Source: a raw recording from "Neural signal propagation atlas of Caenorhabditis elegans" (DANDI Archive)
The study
The authors activate single head neurons of C. elegans one at a time with a cell-sized two-photon spot, usually about every 30 s, while imaging calcium across the head, to measure how activity passes between neurons and compare this with the anatomical wiring.

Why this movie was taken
It is one of many stimulation sessions collected for the atlas; nobody chose this excerpt for what it shows. Worm 20 is an L4 larva, wild-type background (AML462), immobilized but awake, expressing nuclear GCaMP6s and the light-activated actuator GUR-3/PRDX-2 throughout its neurons. Left: fluorescence; small spots are neuronal nuclei, brighter with more calcium; much larger blobs are probably not neurons. Right: dF/F against the first 7 s, orange up, blue down, saturating at ±80%, each frame averaged with the one before. Each frame is a maximum projection of one depth sweep of about 25 planes, 2 per second, for 59 s (119 frames). Stimulus times and targets are unavailable and no ring is drawn. A brief flash may be laser artefact; movement gives paired orange and blue edges. Motion and bleaching are uncorrected, depth is lost, orientation may be rotated or mirrored, and scale is not recorded.

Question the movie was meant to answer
Does calcium change in any head neurons during the session, which spots, when, and in which direction?

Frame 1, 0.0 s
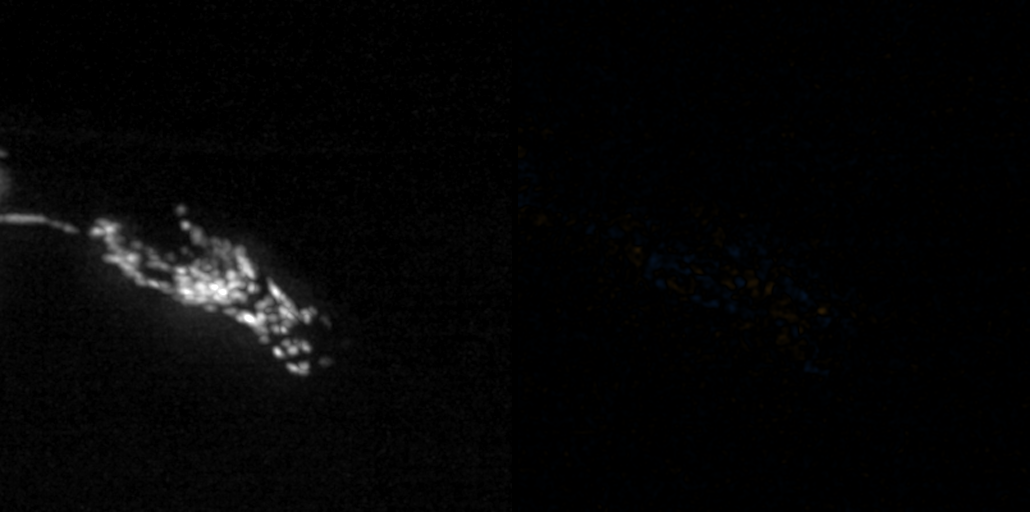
The head ganglia of this L4 worm hold well over a hundred neurons, packed around the pharynx and wired through the nerve ring by chemical synapses, gap junctions and extrasynaptic peptides. Many *C. elegans* neurons signal with graded potentials. Depolarization opens voltage-gated calcium channels, and the calcium reaches the nucleus, where GCaMP6s reports it with a lag and a decay of seconds. The experiment uses GUR-3/PRDX-2, a light- and peroxide-sensing system, to depolarize one neuron at a time and ask which others follow, by rising or by falling.

Here the nuclei form a dense elongated cluster, crowded enough that in projection neurons at different depths overlap. A thin strand leaves one end toward a large blob at the edge of the field; the strand is perhaps a nerve cord or process, which would make that end posterior, and the blob is probably non-neuronal.

No neuron stands out as activated. Nuclei differ in brightness, but expression level and overlap contribute as much as resting calcium may. Relative to baseline, faint rises and falls are interspersed through the ganglia, consistent with small spontaneous fluctuations, noise or slight movement. This frame lies within the baseline window, so small deviations are expected and do not prove the network silent.

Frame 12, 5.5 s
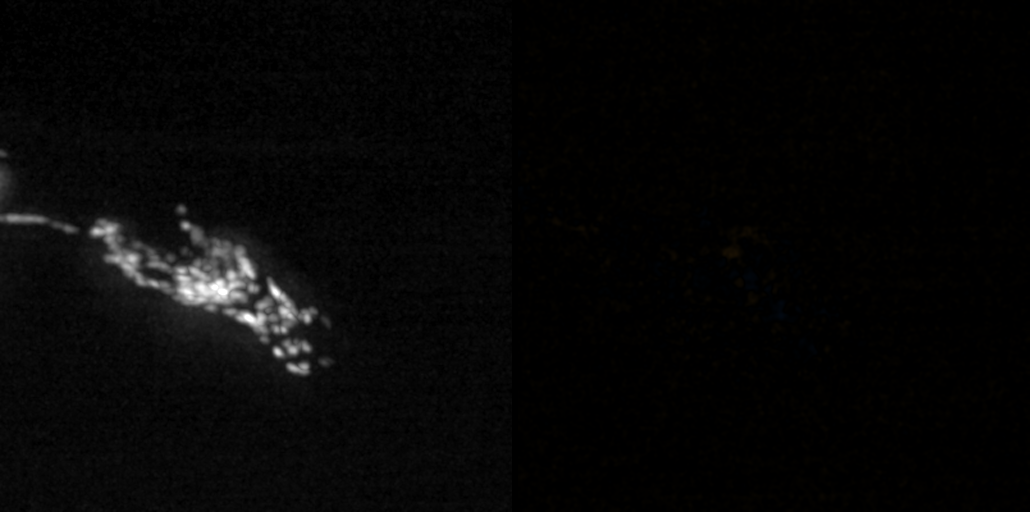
The head network stays close to rest for the first five seconds, and then the animal is probably stimulated. At 5.5 s the empty field around the worm abruptly brightens to about twice its usual faint level, while the nuclei keep their places. In other sessions of this dataset, each recorded two-photon pulse brightens the empty field in the same way, so scattered stimulation light is the likeliest cause. The time and target remain an inference, because no stimulus record is available.

The added light is strongest at the edge of the main ganglion, over a small group of dim nuclei at the base of the short projecting row and just outside them. In the other sessions the local glow usually sits on the aimed-at cell, so a neuron at the row base is the probable target. Its faint dF/F rise at 5.5 s is largely this light and not yet evidence of calcium.

No neuron visibly activates before the flash. The earlier weak rises and falls reverse within a second or two, too fast for calcium leaving a nucleus labelled with GCaMP6s, so noise or slight tissue movement probably explains them.

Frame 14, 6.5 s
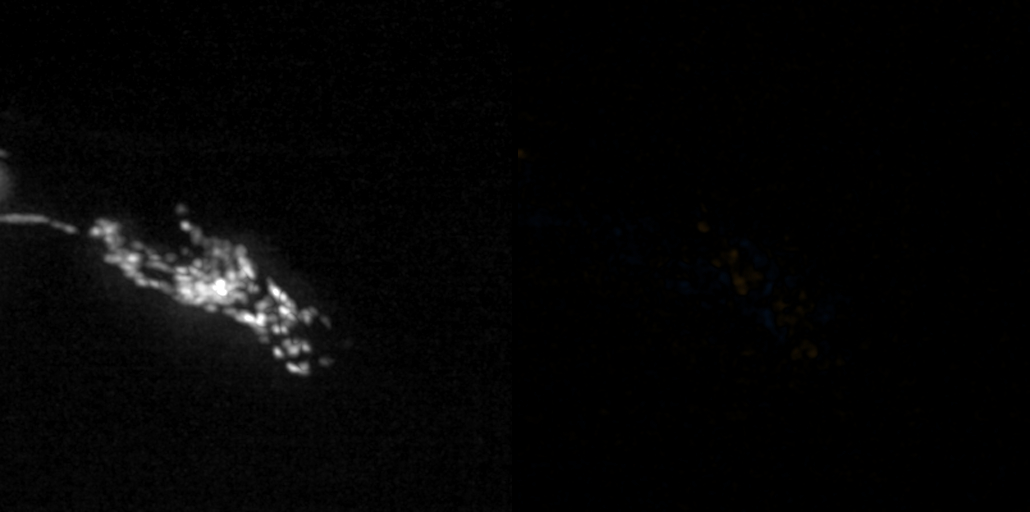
The probable stimulation ends here, and any response at the row base is still too small to separate from movement. The brightening of the empty field is mostly gone at 6.0 s and absent at 6.5 s, as expected for scattered light from a half-second pulse. The dim nuclei at the base of the projecting row fall back with it at 6.0 s, then read nearly half above their early level at 6.5 s. GUR-3/PRDX-2 activation followed by slow nuclear reporting could begin this way.

The head also deforms slightly at 6.5 s. Nuclei in the crowded core merge into a brighter patch, an elongated spot toward the end away from the strand resolves into separate nuclei, and other neurons change in both directions. The ganglion as a whole moves sideways by far less than a nuclear width, so a small change in depth, altering which nuclei overlap, is more likely. An immobilized but awake worm can still contract its head or pharyngeal muscles, which is a plausible cause, though neither is visible. Only a rise at the row base that persists through such shifts would show calcium entry.

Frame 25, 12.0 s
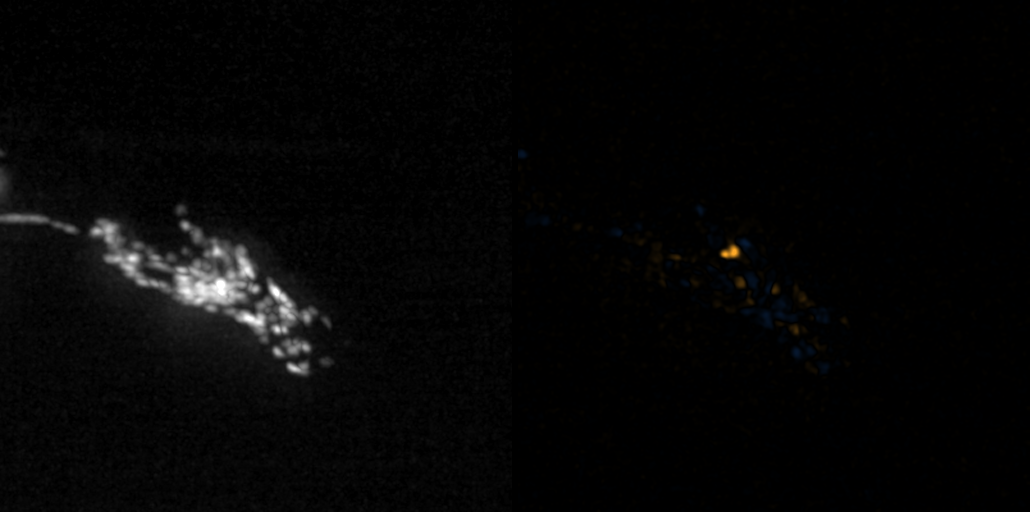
Two neighbouring nuclei at the ganglion's edge, near the base of the projecting row, are depolarizing and taking up calcium. Their GCaMP6s signal is clearly raised by 8.5 s, first in the smaller lobe on the strand side, and both lobes climb together to 12.0 s, when each is more than double its early level. The growth through 9-11 s, while most of the head is quiet, favours calcium over movement, although a small fall alongside suggests some displacement. The lobes could be coupled neurons or two cells caught by one stimulus, although partial overlap of a single nucleus is not excluded.

The climb begins within about three seconds of the probable pulse near this spot, so direct drive through GUR-3/PRDX-2, or very early transmission to a neighbour, is the leading explanation. Spontaneous activity with this timing cannot be ruled out without the stimulus record. A ramp lasting seconds fits graded depolarization reported slowly from the nucleus.

The scattered rises and falls at 7.5 and 12.0 s fade between those times, so they are probably tissue shifts. A weak dip farther from the strand persists through 9-11 s; inhibition is possible, but so is changed overlap.

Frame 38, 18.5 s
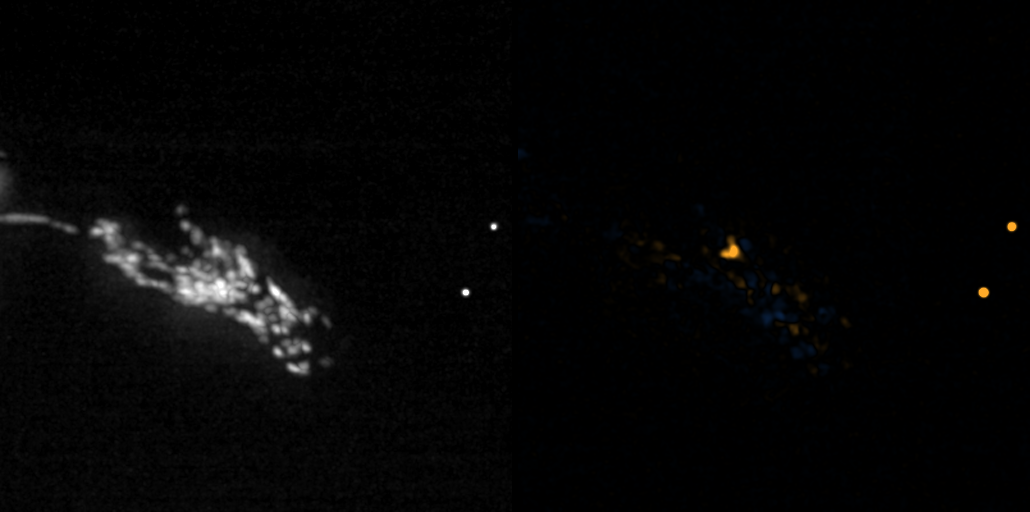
The neurons at the base of the projecting row keep taking up calcium until about 16 s, when their GCaMP6s signal reaches roughly two and a half to three times its early level, and then level off. The display saturates over part of this climb, but the fluorescence itself shows it. The strongest evidence for calcium comes at 13.0 s, when nearly all the other nuclei sit close to baseline and this signal remains.

A third nucleus on the row side is probably joining more weakly. It rises gradually after 10 s and is about 40-50% above its early level by 18.5 s, producing the small extension toward the row. Coupling to the active cells, weak stimulation of an adjacent cell or light spilling over from the brighter neighbour could each contribute.

The other rises and falls largely vanish at 13.0 s and then return in nearly the 12.0 s pattern, as a head shifting between two postures would produce. The weak dip away from the strand persists more consistently, so inhibition stays possible. Two round spots appear at 18.5 s outside the ganglion and are probably artefact, not neurons; no new neuronal response accompanies them.

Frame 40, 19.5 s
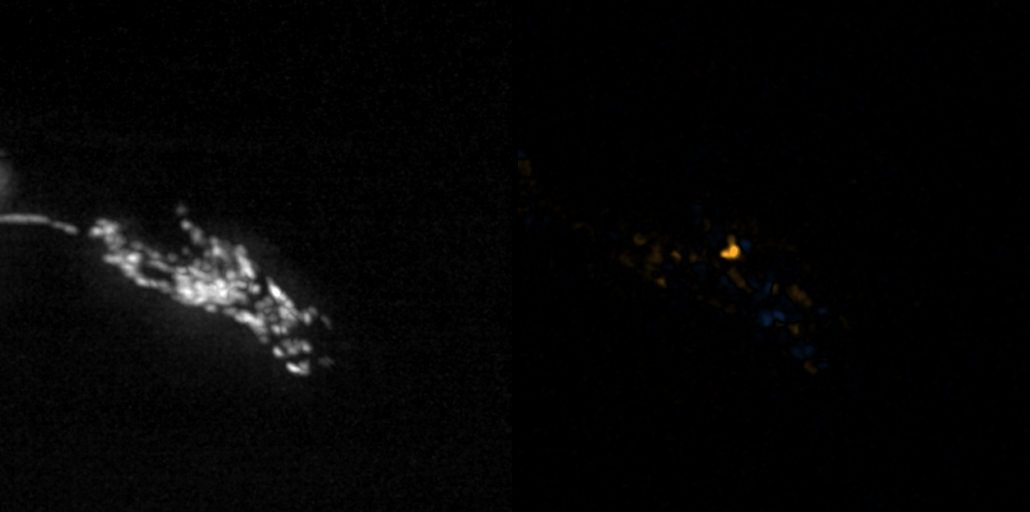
The neurons at the base of the projecting row stay depolarized, their GCaMP6s signal still near its highest level about fourteen seconds after the probable pulse. The weaker nucleus on the row side also stays about half above its early level, so it has not dropped out, although light from its brighter neighbour may contribute.

The two round spots outside the ganglion are gone from the fluorescence by 19.0 s. GCaMP6s unbinds calcium over seconds, so such an abrupt loss rules out a neuronal transient and strengthens the artefact reading; their persistence in dF/F at 19.0 s comes from frame averaging.

Faint rises spread through the strand end of the ganglion at 19.5 s, and the edge of the large, probably non-neuronal blob changes too, so the tissue probably shifted slightly. One small nucleus among them has crept up since about 16 s, which could be slow calcium entry. The weak dip in the half away from the strand persists, with a faint rise beside it, leaving inhibition and displacement unresolved.

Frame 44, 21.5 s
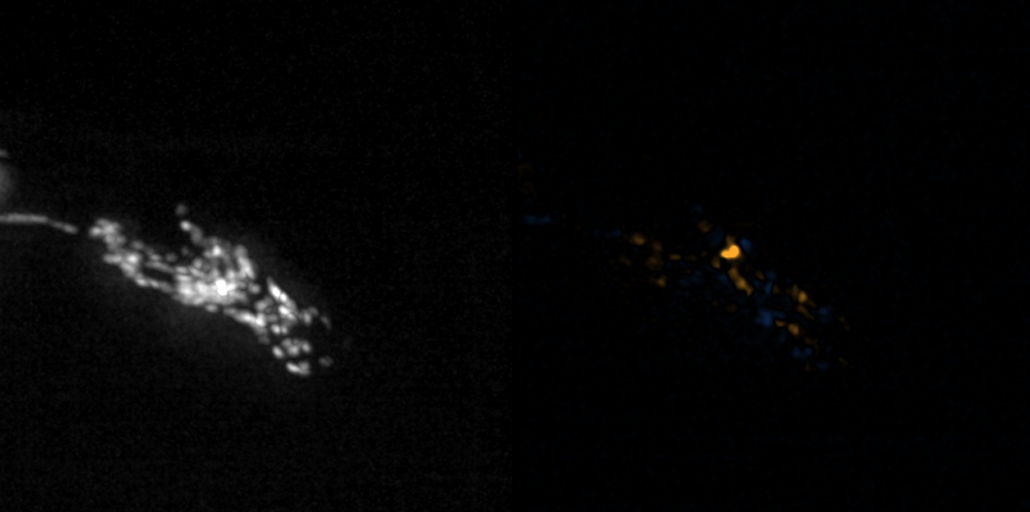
The neurons at the base of the projecting row stay depolarized, their GCaMP6s signal still near the display limit about sixteen seconds after the probable pulse. The outline looks compact by 21.5 s because the inner nucleus brightens in this posture while the outer one reads lower; averaged over these two seconds, the outer nucleus is still some 40% above its early level.

A nucleus in the crowded core also looks brighter between 20.0 and 21.5 s, as an elongated rise strengthens beside it in dF/F. The half-second onset, and the same brightening during earlier posture changes, make nuclei sliding into overlap more likely than a recruited neuron.

A small nucleus at the strand end of the ganglion is a better candidate for slow activation: it keeps its position and is now about 30% above its early level, where it was near baseline at 15 s. Small rises sharpen among falls in the half away from the strand, while the strand itself dips slightly. That mixture favours continued small tissue movement over widespread activation or inhibition.

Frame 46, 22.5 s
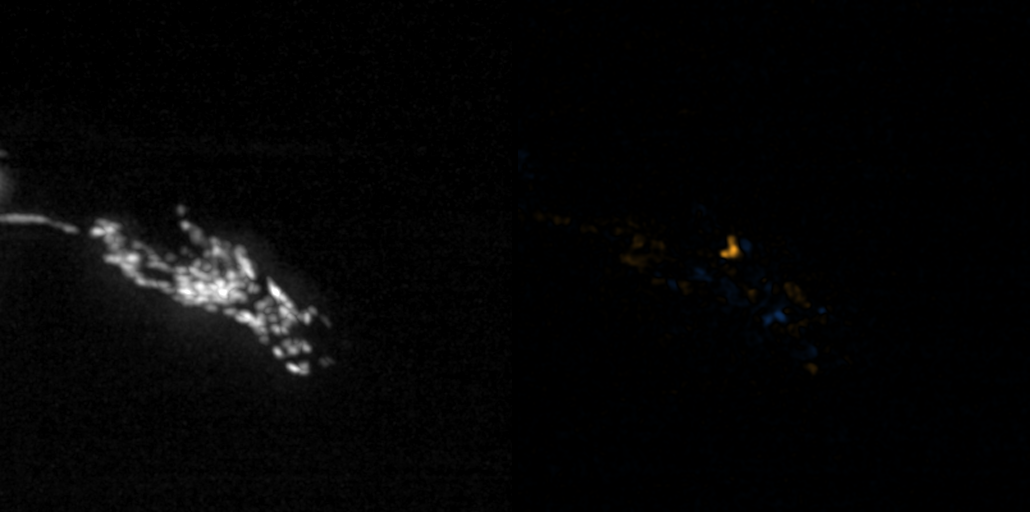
The core brightening was probably not a recruited neuron. Its bright nucleus drops back among its neighbours between 21.5 and 22.0 s, and by 22.5 s the elongated rise beside it has given way to a faint fall; its presence at 22.0 s is largely explained by frame averaging. Nuclear GCaMP6s normally loses signal over seconds, so a half-second loss fits nuclei sliding out of overlap better than calcium clearance.

The neurons at the base of the projecting row stay active, about seventeen seconds after the probable pulse, but their signal slips just below the display limit by 22.5 s and the lobes thin. Calcium clearance may be starting to outpace entry as the depolarization wanes, yet the same tissue shift could cause this; a continuing decline over several seconds would separate them. The dip away from the strand persists, still unresolved between inhibition and displacement.

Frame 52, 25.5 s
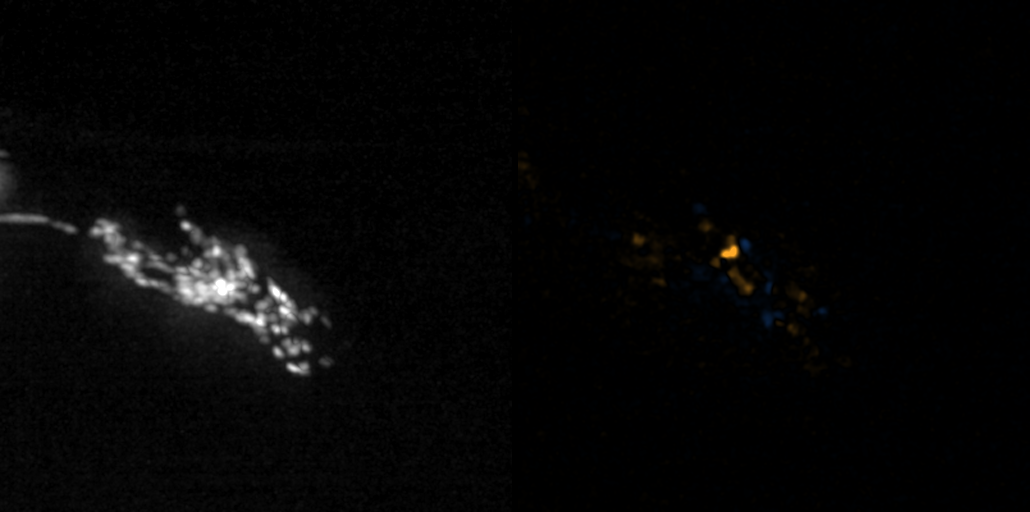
The main neuron at the base of the projecting row is still depolarized about twenty seconds after the probable pulse, but it is now probably losing calcium slowly. Its GCaMP6s signal swings between postures, strong at 23.0-23.5 and 25.5 s and thin at 24.5-25.0 s. Averaged over both postures it has slipped from about 150% to about 120% above its early level, a gradual decline that a flicker alone would not produce. Calcium clearance outpacing a fading depolarization would explain it.

The head is probably moving between two slightly different postures. The core nucleus and the elongated rise beside it return at 23.0-23.5 s, fade by 24.5 s and reappear by 25.5 s, while the active group switches between a compact and a taller outline in step. Repeated half-second gains and losses fit changing overlap better than nuclear calcium. Small head or pharyngeal contractions could drive this. The outer nucleus meanwhile holds about 60% above its early level, and the strand-end nucleus continues its slow rise. The dip away from the strand also persists while changing shape, so inhibition remains possible but unproven.

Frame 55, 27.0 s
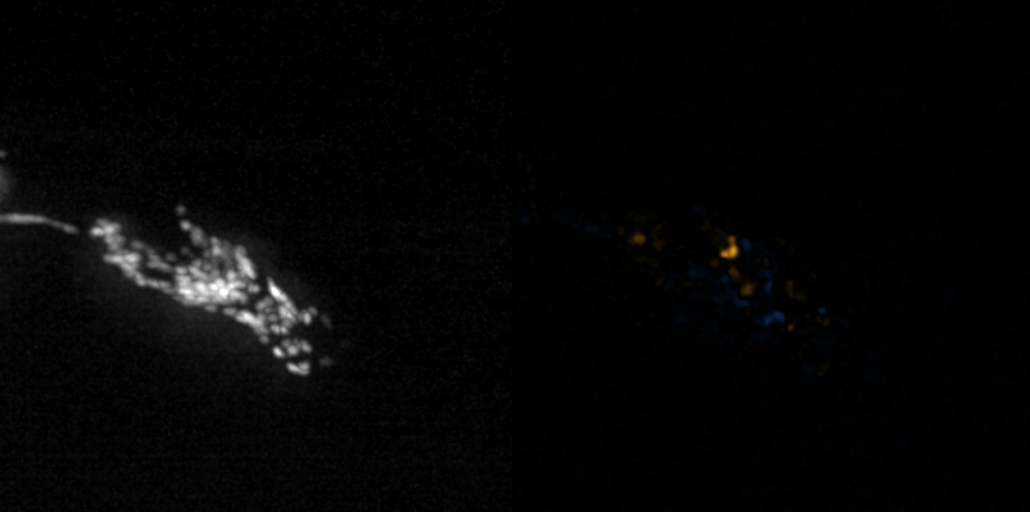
The main neuron at the base of the projecting row goes on losing calcium slowly, and by 27.0 s its average signal is about 100% above its early level, down from about 160% near 16 s. A small posture change exaggerates the last step, as its outline becomes taller and the elongated rise beside the core fades and splits, but the slower trend continues beneath it. The outer nucleus does not follow: it holds about 60% above its early level, so the two probably belong to different cells.

The core nucleus loses its prominence again without any lasting response, further weakening the case for recruitment. A small nucleus near the strand end of the ganglion is probably taking up calcium. It has risen gradually over about ten seconds to roughly 50% above its early level and stays in place while its fainter neighbours fade. The rise is slow and weak, so modest synaptic or extrasynaptic drive would fit. The dip away from the strand also persists and broadens a little; a neuron held below its baseline activity could do this, but the mixed rises and falls around it keep displacement likely.

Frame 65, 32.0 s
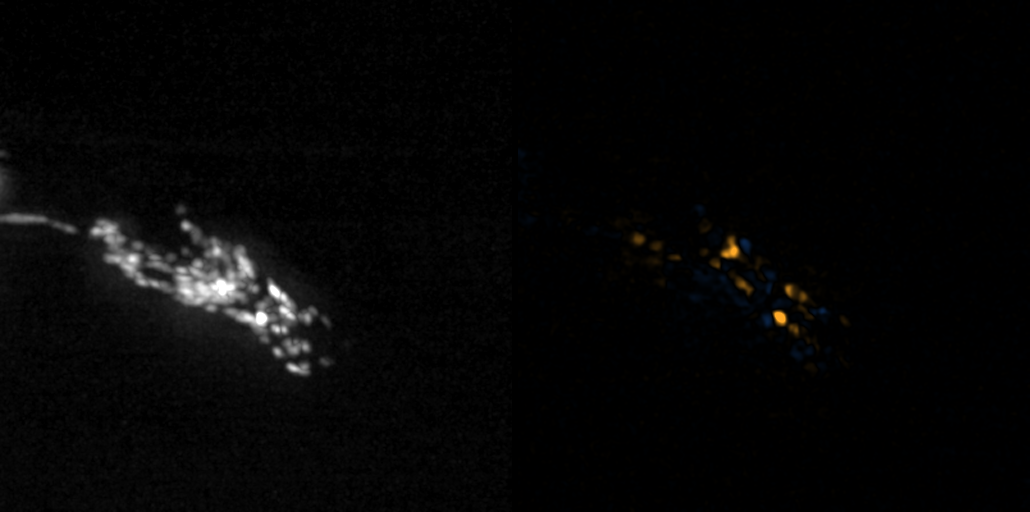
Two neurons in the half of the ganglion away from the strand take up calcium almost together. A compact round nucleus jumps between 30.5 and 31.0 s, as the neighbouring dip narrows, and by 32.0 s it is among the brightest in the head. Facing it across the ganglion, a nucleus within the elongated spot steps up by about a quarter at 31.5 s and holds at 32.0 s. Onsets of half a second, separated by no more than about half a second, suggest strong depolarization delivered by coupling or shared input. Both come some 25 s after the probable pulse, so a direct response to it is unlikely; spontaneous or network-driven activity fits better.

The head also shifts posture at 32.0 s: the elongated nucleus splits and the core rise lengthens, so the weaker rises around it are probably displacement, and the facing neuron needs to persist to be certain. The round cell's position had dimmed slowly beforehand, so it could be rebounding from suppression or lie over a dimming neighbour.

The main row-base neuron continues its decline, about 90% above its early level through 28-31 s, and brightens only briefly with the posture change at 31-32 s.

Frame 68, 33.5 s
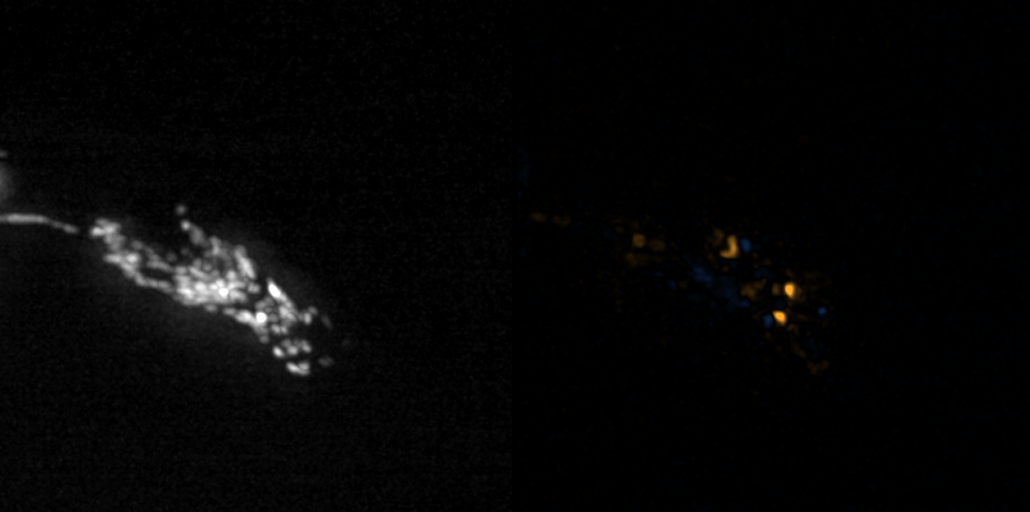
Both neurons away from the strand hold their calcium, so the paired activation is real and not a laser flash. The round nucleus stays bright and in place about 2.5 s after onset, its apparent shrinkage in dF/F coinciding with a posture change. The nucleus facing it keeps the step it made at 31.5 s and is about half again as bright as at the start by 33.5 s. The paired rise over the elongated spot condenses onto this one cell as the other part, which moved with posture, fades.

The two cells therefore rose about half a second apart, which is at the sampling limit. Electrical coupling, a common input or a left-right pair acting together would all fit, and the order does not show which drives which.

The main row-base neuron stays raised about 28 s after the probable pulse but narrows to a hook as posture changes, on top of its slow decline. The diffuse dip along the core deepens slightly; inhibition is possible, but so is altered overlap. General bleaching is unlikely, because most nuclei keep their brightness.

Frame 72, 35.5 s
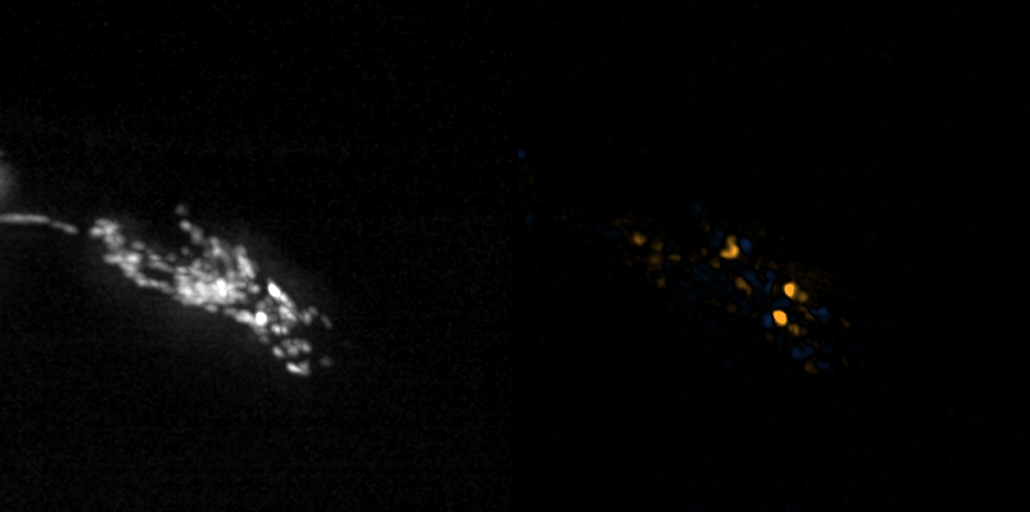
Two neurons facing each other across the half of the ganglion away from the strand are active together. The round neuron's GCaMP6s signal broadens and stays at the display limit by 35.5 s, about 4.5 s after onset. The facing neuron creeps up to about 60% above its early level and holds there through a posture shift at 35.0-35.5 s, which confirms sustained activity. Coupling or shared input would explain the near-simultaneous onset, although coincidence cannot be excluded from one event.

That shift scatters small rises and falls across the ganglion, including faint rises beside both active nuclei, so recruitment of more neighbours is not supported. The diffuse dip along the core breaks up at the same time, which argues against steady inhibition or bleaching as its main cause.

At the row base, the main neuron's signal recovers only with the posture change, while the outer nucleus stays about 60% above its early level. The strand-end nucleus is near its highest, about half above its early level.

